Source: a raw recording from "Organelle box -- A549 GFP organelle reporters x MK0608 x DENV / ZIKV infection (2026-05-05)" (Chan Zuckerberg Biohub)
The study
Live human lung adenocarcinoma cells (A549) carrying one GFP organelle marker and one mCherry virus reporter are imaged with or without dengue or Zika virus, and with the antiviral MK-0608 or its solvent DMSO. With this marker, the wells filmed are uninfected + DMSO, uninfected + MK-0608 (30 µM) and Zika + DMSO.

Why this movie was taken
It is one of 16 fields of the uninfected, DMSO well (E2), a no-virus, no-drug control; fields may overlap and were not chosen for what they show. Top left: GFP-SEC61B (endoplasmic reticulum), maximum projection that may not span the whole cell depth. Top right: label-free phase, one plane. Bottom left: mCherry reporter pAL17 (Zika translocation sensor); from general knowledge, such sensors are anchored in the endoplasmic reticulum and move into the nucleus once the viral protease cuts them. Bottom right: merge, GFP green, mCherry magenta. Spinning-disk confocal, 0.353 µm per pixel. Four frames only, at 0, 6, 12 and 18 h after the first; cells can move, divide or detach unseen between them. Display gamma 0.7, fixed contrast, bright parts may saturate; no correction for bleaching, drift or focus.

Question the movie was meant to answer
Without virus or drug, how do the cells, the endoplasmic reticulum marker and the reporter's location look over 18 h, and what, if anything, changes?

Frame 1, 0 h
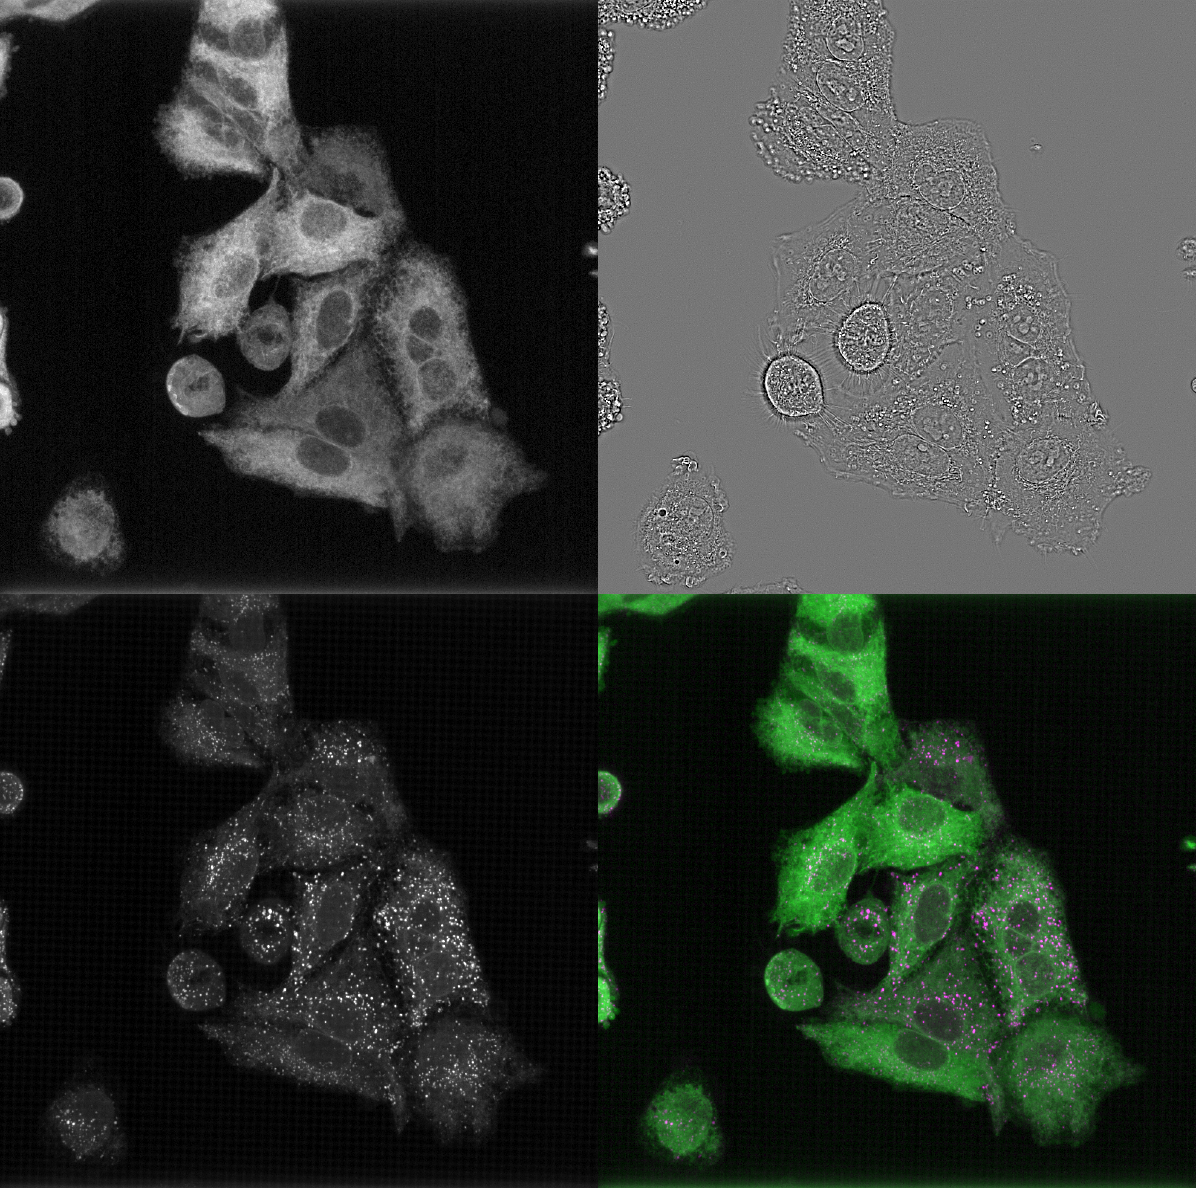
These A549 cells, a lung adenocarcinoma epithelial line, grow as a spread, cohesive island with a few separate neighbours. Their endoplasmic reticulum (ER) is a continuous membrane system for making proteins and lipids, and it includes the nuclear envelope. GFP-SEC61B, a subunit of the ER translocon, accordingly fills the cytoplasm, thins into a lacy network at the cell margins, and rims dim nuclei. Its level differs between neighbours, probably through unequal expression and cell thickness.

Zika remodels ER membranes for replication, and its protease should release the mCherry sensor into nuclei; a similar ER-anchored reporter stays cytoplasmic in uninfected A549 cells and moves to the nucleus on infection [PMC5850402]. With neither virus nor drug, this well tests how far ER and sensor vary on their own.

At the start the sensor looks uncut: nuclei are no brighter than the surrounding cytoplasm, which carries a faint diffuse signal, and the sensor faintly outlines some nuclei, as ER anchoring predicts. Many puncta, most abundant in some cells, may be lysosomes holding mCherry, which stays fluorescent there [PMC3931630], or sensor aggregates; no marker here decides.

The culture appears to be proliferating. Two cells have rounded up, still tethered by retraction fibres, and their ER surrounds a dark, irregular centre, as expected if condensed chromosomes exclude it; mitosis is likely, though DNA is unlabelled. One large cell holds three closely packed nuclei, each with its own SEC61B rim and nucleoli in phase, which is not unusual in this aneuploid line.

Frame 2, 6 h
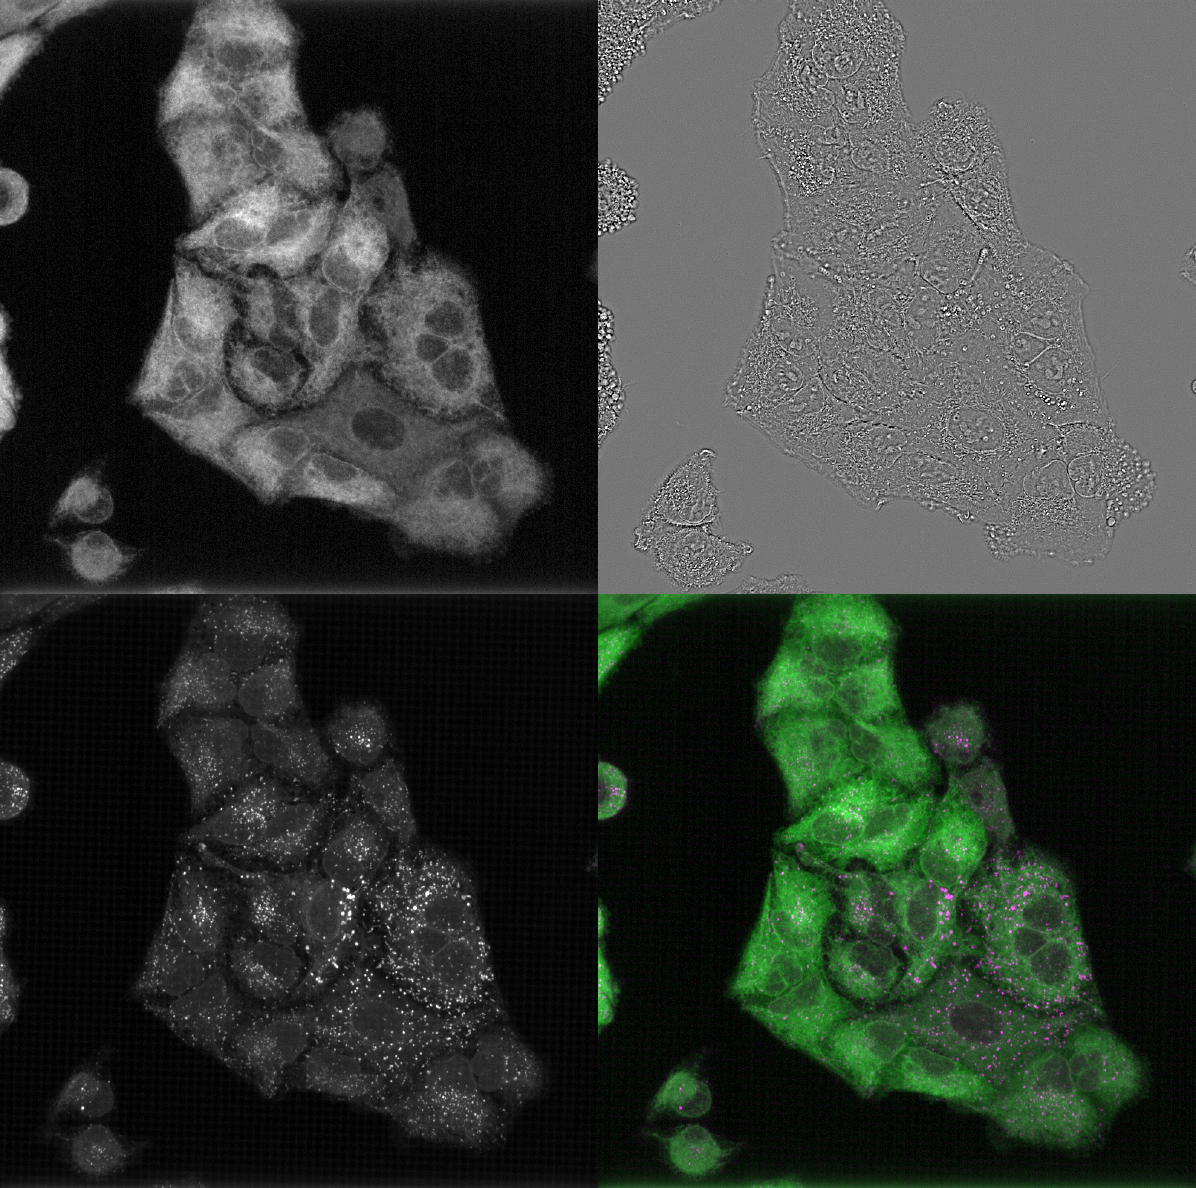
Over these 6 h the culture behaves like a dividing, motile epithelium: the island gains smaller cells, and its deep notch and inner gaps close as neighbours spread into contact. Both rounded cells are gone. Small spread cells occupy their places, including a comparatively dim, puncta-rich pair where the puncta-rich round cell sat, which supports the mitosis reading, though division itself fell between frames. The isolated cell is now two smaller cells, and pairs also stand where single cells lay at three places on the island's margin. One such pair replaces the SEC61B-dim cell near its upper end and is equally dim. At least five starting cells have therefore probably divided.

The ER re-forms normally after these probable divisions, with SEC61B again filling the cytoplasm and rimming nuclei. The large cell keeps its three nuclei and has stayed undivided, so its multinucleation is not just a late stage of one division.

The sensor still looks uncut, with no clear nuclear accumulation and a faint outline around several nuclei, as expected of an ER-anchored protein. Its puncta persist, probably shared between daughters. One central cell has fewer but larger ones beside its nucleus, covering about the same total area as before, so existing puncta have probably clustered or fused rather than multiplied; such clustering therefore needs no virus.

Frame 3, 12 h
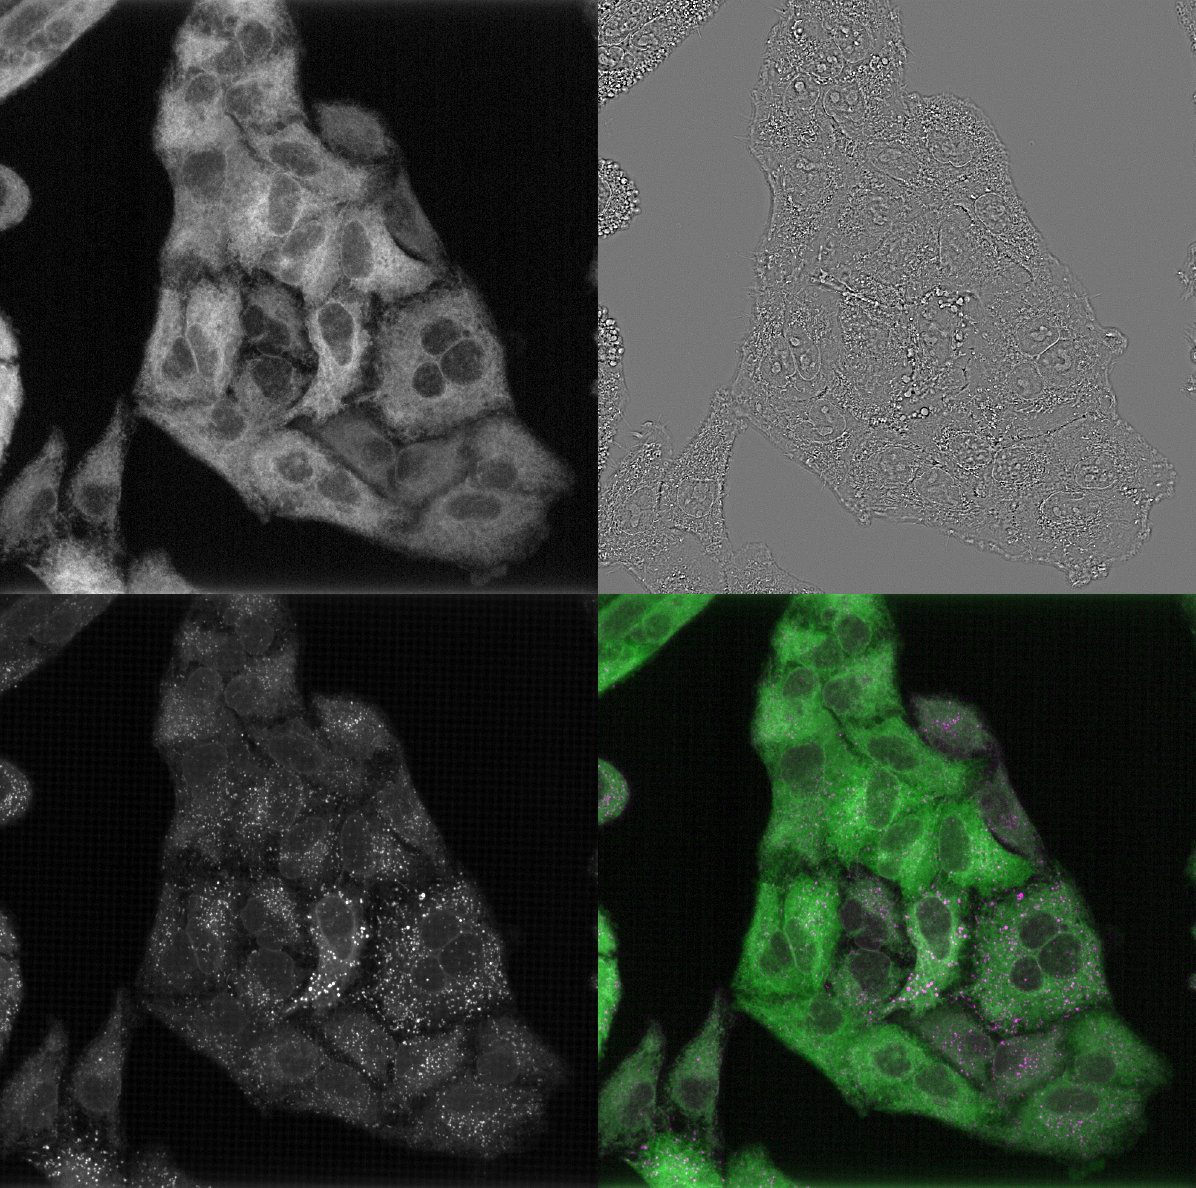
The island keeps proliferating and tightening without virus or drug. The large, SEC61B-dim cell beside the multinucleated one has been replaced by two adjoining cells, each with one nucleus and similarly weak SEC61B. They are probably its daughters, which would mean that a cell's marker level is partly inherited and explains some of the differences between neighbours. The isolated pair has probably flattened and elongated, one cell now reaching the island's corner, while more cells have moved in behind, consistent with migration and spreading.

The ER stays intact, with clear nuclear rims and lacy margins and no sign of collapse. The three-nucleus cell is still undivided, consistent with stable multinucleation.

The sensor still shows no clear nuclear accumulation, but the central cell has changed. It has narrowed, its puncta crowd into a tapered end, and its diffuse cytoplasmic sensor is about 1.6 times brighter than at 6 h. The interior of its nucleus stays at the earlier level inside a bright sensor rim, so the extra sensor is probably uncut and ER-bound. SEC61B rises about 1.4 times in the same cytoplasm, so a thicker cell could explain much of the increase. Refractile granules lie in the same region in phase, which mildly favours vesicles such as lysosomes for the puncta, though overlap is not identity.

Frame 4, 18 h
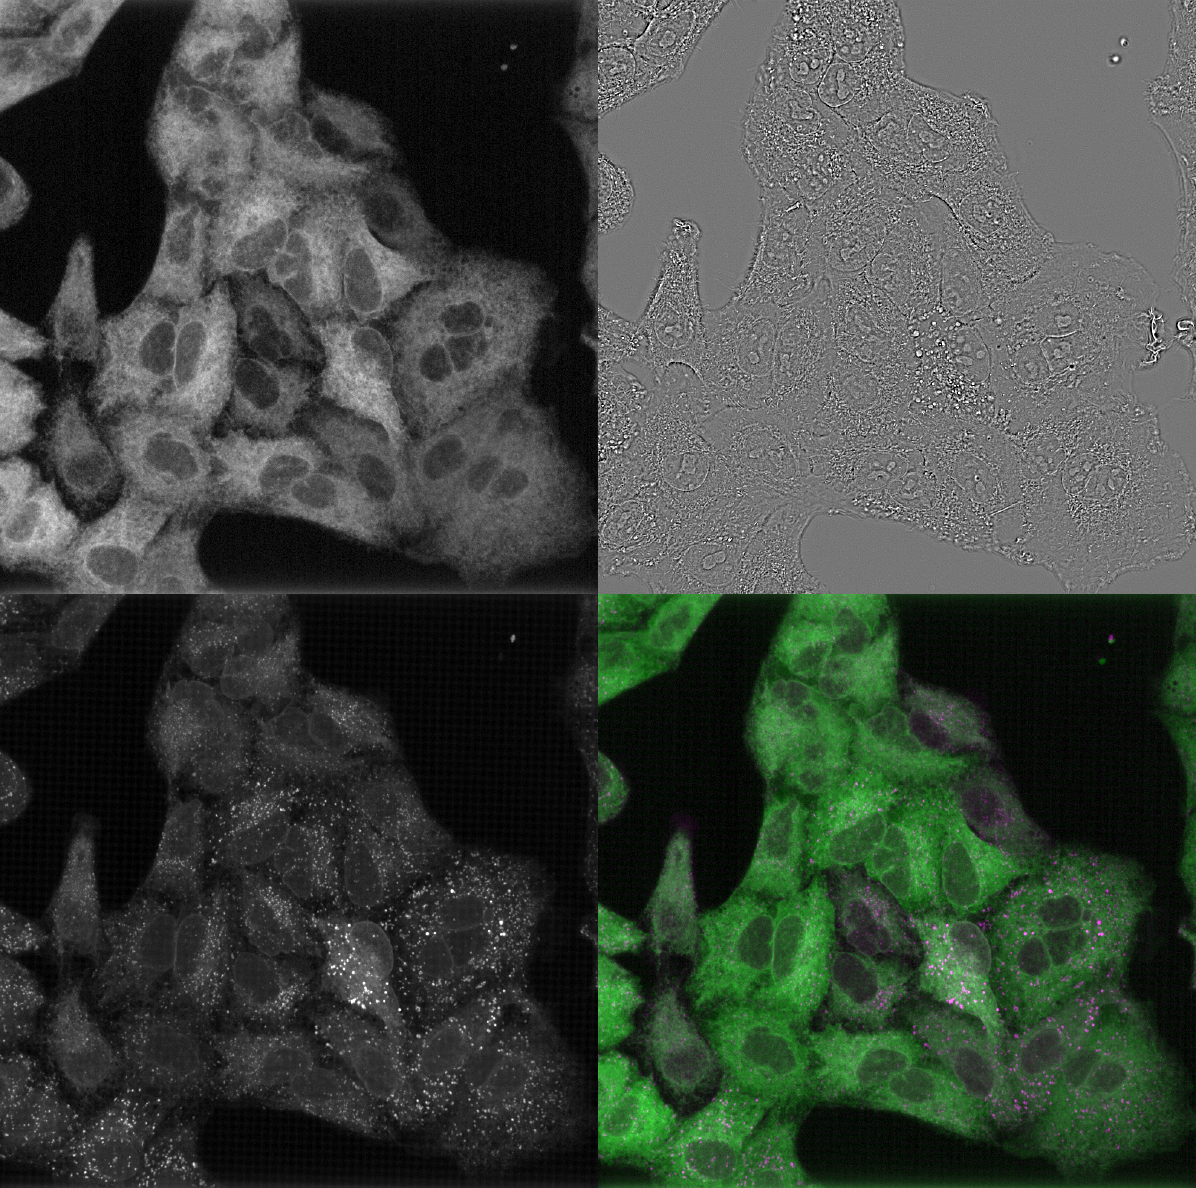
The epithelium now expands mainly by spreading and joining its neighbours: cells at the island's lower-left advance to meet incoming cells, leaving an arched gap, while the opposite margin broadens, and cells cover 68% of the field, up from 53% at 12 h. Tapered single cells beside this front suggest continued migration. No rounded cell is visible, so this frame adds no direct evidence of division. In the broadening margin, two nuclei that lay in separate cells now abut within one SEC61B sheet without a clear border; overlap is likely, fusion possible.

SEC61B still fills the cytoplasm and rims nuclei, so the ER keeps its organisation as cells change shape. The multinucleated cell remains undivided, with one of its three nuclei now notched; bright SEC61B lines also indent nuclei in the upper island, probably nuclear-envelope folds or closely apposed nuclei.

The puncta-rich central cell has broadened, with prominent round vesicles in phase, and its diffuse cytoplasmic sensor has risen further, to about twice the starting level. One part of its nucleus looks bright in sensor, but SEC61B is equally raised there, so cytoplasm overlies it; the uncovered part stays near its earlier level, at about half the cytoplasmic signal. This argues against release. Elsewhere, no convincing nuclear accumulation appears. Bright puncta have become sparser per cell area, by about 60% since 0 h, while faint puncta and diffuse signal hold steady. Over 18 h, this control thus shows growth, movement and variable puncta without evident ER collapse or sensor activation.

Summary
A549 cells make membrane and secreted proteins in one continuous ER, which includes the nuclear envelope. SEC61B, part of the translocon, marks it, and an uncut sensor should stay outside the nucleus. At 0 h the cells formed a notched island with two rounded, probably mitotic cells. By 6 h small spread cells, including an apparent pair, had replaced these, the isolated cell and several margin cells had become pairs, and the gaps had closed. By 12 h two cells occupied the place of a large SEC61B-dim cell, probably another division. By 18 h the island had spread and joined incoming cells at its lower left, with no rounded cell visible; cell cover rose from 37% to 68% of the field in all. Division and migration are inferred, because both fell between frames. SEC61B filled the cytoplasm and rimmed nuclei throughout. Sensor puncta persisted in variable number, larger in one central cell at 6 h, but bright ones became sparser per cell area. That cell's diffuse sensor brightened from 12 h. A cell with three nuclei from the start remained undivided.

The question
Without virus or drug, the cells become more numerous, spread and make contacts, while the ER keeps its reticular and nuclear-envelope pattern in all four frames. The sensor stays mainly outside nuclei as faint diffuse signal, nuclear outlines and puncta. The central puncta-rich cell doubles its cytoplasmic sensor, but the uncovered part of its nucleus stays near its starting level; only the part overlain by SEC61B-rich cytoplasm brightens, which argues against release, though a slight leak cannot be excluded. In Zika-infected fields of the same experiment many nuclei become evenly bright by 12 h, which none does here. The movie answers clearly for culture growth and overall ER organisation, and well for large sensor shifts, but not for small ones, because cytoplasm can overlie nuclei. One field cannot give a background activation rate.

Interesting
1. The central cell has larger puncta at 6 h, brighter diffuse sensor by 12 h, and prominent phase vesicles by 18 h. Total puncta area does not grow, and SEC61B rises less than the sensor (about 1.4-fold against 2.2-fold), so thickness alone may not explain it. Lysosomal overload, stress or raised sensor expression are possible; the cause is uncertain. LysoTracker or LAMP1 staining, a viability dye and optical sections would help.

2. SEC61B dimness seems to follow lineages: a dim cell near the island's upper end and the large dim cell are each succeeded by dim pairs. Inherited expression level is likely, with moderate confidence, though thickness also matters. Imaging every 10 minutes with lineage tracking would test it.

3. Bright puncta thin out by about 60% per cell area over 18 h, while faint puncta and diffuse signal hold steady; three other fields of this well show the same direction. Dilution by division and growth is plausible, but bleaching of puncta or focus change is not excluded. Tracking puncta through divisions, with an unexposed control, would separate these.

